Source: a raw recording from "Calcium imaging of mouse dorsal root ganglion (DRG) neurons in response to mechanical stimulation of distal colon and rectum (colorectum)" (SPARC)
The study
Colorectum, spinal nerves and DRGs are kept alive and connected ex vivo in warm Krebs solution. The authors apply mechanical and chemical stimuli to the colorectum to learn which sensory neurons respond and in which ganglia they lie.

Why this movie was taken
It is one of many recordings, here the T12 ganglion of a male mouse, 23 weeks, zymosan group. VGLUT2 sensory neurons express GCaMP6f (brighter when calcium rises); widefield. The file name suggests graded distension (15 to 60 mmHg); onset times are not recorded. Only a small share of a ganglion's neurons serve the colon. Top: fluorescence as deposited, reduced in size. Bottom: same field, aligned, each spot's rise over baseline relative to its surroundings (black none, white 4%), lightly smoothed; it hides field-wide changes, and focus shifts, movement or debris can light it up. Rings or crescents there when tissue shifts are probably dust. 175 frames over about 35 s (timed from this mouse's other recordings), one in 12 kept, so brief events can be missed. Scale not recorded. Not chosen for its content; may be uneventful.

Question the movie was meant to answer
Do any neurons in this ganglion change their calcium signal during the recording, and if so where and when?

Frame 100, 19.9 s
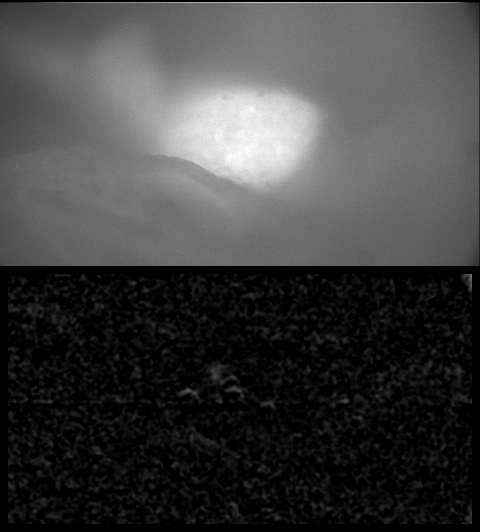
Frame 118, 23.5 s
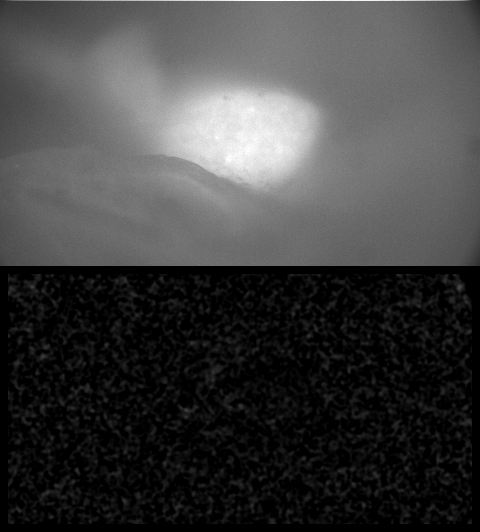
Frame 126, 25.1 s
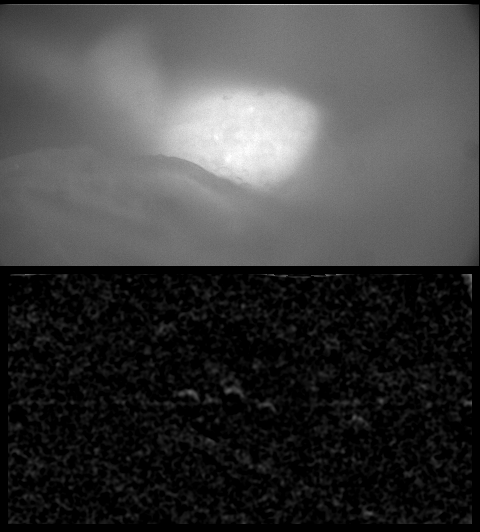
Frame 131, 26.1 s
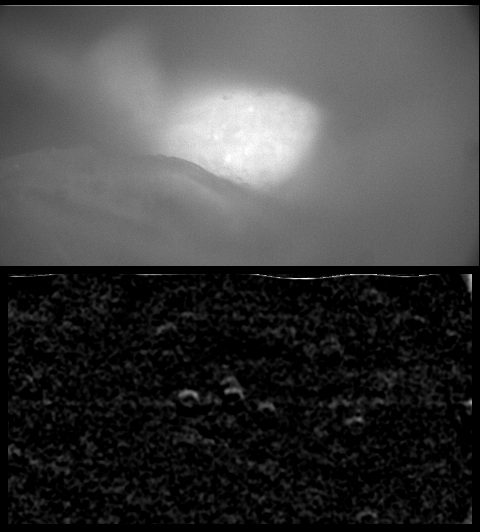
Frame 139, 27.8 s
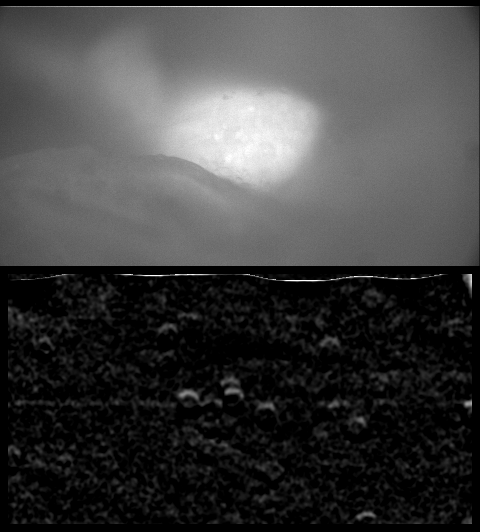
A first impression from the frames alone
One T12 neuron fires a brief burst just after the third displacement is released. Seen: a filled spot appears at about 23.7 s, peaks near 24.1 s at about 3.5% over its surroundings and is nearly gone by 24.9 s, with a trace at 25.1 s. The ganglion is at its rest position throughout, and no other soma does this. The fast rise and decay over about a second fit spikes opening somatic calcium channels followed by calcium clearance. It begins 0.2 to 0.4 s after the third displacement ends, and no burst follows the other three releases. Inference: it could be a colonic off-response, spontaneous firing in an inflamed mouse, or spikes set off by the recoil tugging the axon or soma itself. The earlier summary says the same position lights up in this ganglion's shear recording. That would make it a real recurrent source but would weaken a link specific to distension.

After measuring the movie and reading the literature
One sensory neuron flickers once, cause unproven
In a mouse sensory ganglion one nerve cell really did brighten for about a second just after the third of four gut-stretch steps ended, but it did so after only that one step, and it also became active in a gut-flushing recording seconds after the flow had apparently stopped, so irregular firing is more likely than a signal of release.

A sensory neuron's cell body brightens when spikes let calcium in. The reader saw one T12 soma do so just after the third tissue displacement ended. The event is real: one event, one cell. In the deposited frames at x=253, y=100 the signal rises from frame 118 to 3.5% at 121-122 and is gone by about 126, z=10.8, decay constant 0.45 s. The surrounding ring stays flat, and no other of 517 positions does as much after this release. It is fixed in place and unsaturated. The deposited file was already registered; its border shows four displacements of growing size, consistent with 15, 30, 45 and 60 mmHg steps. The cell rises 0-0.4 s after the third release.

The count speaks against a release signal. There is an event after 1 of 4 releases here, none after the largest, and 0 of 4 in Lyr1. Lyr1 is at another focal setting, where a strongly blurred copy could be missed. One random event would land this close to a release with probability 0.05-0.07 before selection.

The same cell is active in 1 of 3 other recordings of this ganglion. In the Lyr2 shear movie it climbs in steps from about frame 166 to about 8% at the last frame, roughly 5 s after tissue jitter marking the flow stopped. This favours irregular firing. Against that reading, both active episodes followed the end of a stimulus, and a second compact source in the shear movie rose to 3.6% from about frame 160. A shared delayed effect is therefore possible. Recoil is weakened because the largest recoil did nothing.

'Burst' is too strong. Single spikes in this preparation give over 3-3.5% for about 1.3 s; the 0.6 s rise could mean several. One frame in 12 was kept, so spike number is unknown and brief spikes after other releases could be missed. Averaging did not create the event.

I had read a soma in another mouse's L1 ganglion as firing irregularly; its transients may overlap early distension steps, so I no longer use it. Whether zymosan matters, or whether this cell serves the colon, is untested.

The source paper, as far as read, reports responses during stimulation only. Spontaneous calcium transients in ganglion neurons of inflamed mice are published (PMC11017743). I put firing of some kind at 97%, irregular firing 55%, release response 18%, delayed effect 12%, recoil 12%. What would decide it: many releases at one focus, before and after nerve block, plus the 60 Hz frames.

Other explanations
(1) Colonic off-response to release (third, inferred 45 mmHg): 18%. For: 0-0.4 s lag. Against: 0 of 3 other releases here including the largest, 0 of 4 in Lyr1. The Lyr1 silence is informative only if focus is similar: an injected copy is found sharp (z 9-16) or blurred by 3 px (z 6-12), but blurred by 6 px gives z 2-7 against real maxima of 2.5-3.2. (2) Delayed after-firing or a slow chemical or pressure effect following stimulation: 12%. For: late activity of this cell and a second source in the shear movie. Against: nothing after the final, largest step in the 24 frames left. (3) Recoil tugging axon or soma: 12%. For: tissue had just snapped back. Against: the largest recoil (frame 150) gave nothing and the shear episode had no jerk. (4) Motion, focus, dust, debris or processing: 3%. Against: fixed in tissue, filled, present in the deposited panel, ring flat, same place in a second recording. Focus in the shear movie rose only about 2% at the very end, within its scatter.

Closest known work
Nearest opened: PMC11017743 (passages): spontaneous calcium transients in L4 ganglion neurons of mice with an inflamed paw, silenced by lidocaine on the nerve; same kind of event, but GCaMP6s, in vivo, somatic. PMC7991386 (opened, partly): same rig; single-spike transients of similar size and duration; reports stimulus-evoked activity. PMC6513768 (opened, partly): lumbosacral ganglia; one action potential gives over 3% and recovers in 1-2 s. PMC3791392 (title and abstract opening only): stretch-activated firing of mouse colon endings. Four searches surfaced no gut off-response paper; that does not show none exists. What is left as new: only a single unexplained post-release event.

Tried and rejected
Dust or camera-frame spot: position fixed in tissue, seen in two recordings. Saturation: no. Focus change at release: no matching change. Release or onset response in the main movie: only release 3; release 85 is z 2.3 without a compact event. Lyr1 movies: none, with injected control. L1 movie as an example of spontaneous firing: withdrawn. One soma there has transients near frames 25, 36, 52-74, but small sub-pixel shifts from about frame 33 mean early distension steps may overlap them. 20200323 T12: more than 5 px late shift, not interpretable. Corner-vignette motion: too noisy; jitter was used instead. Projection or excerpting: the event is in single deposited frames, so averaging did not make it, but one frame in 12 was kept, which could hide brief single spikes after other releases and hides spike number.

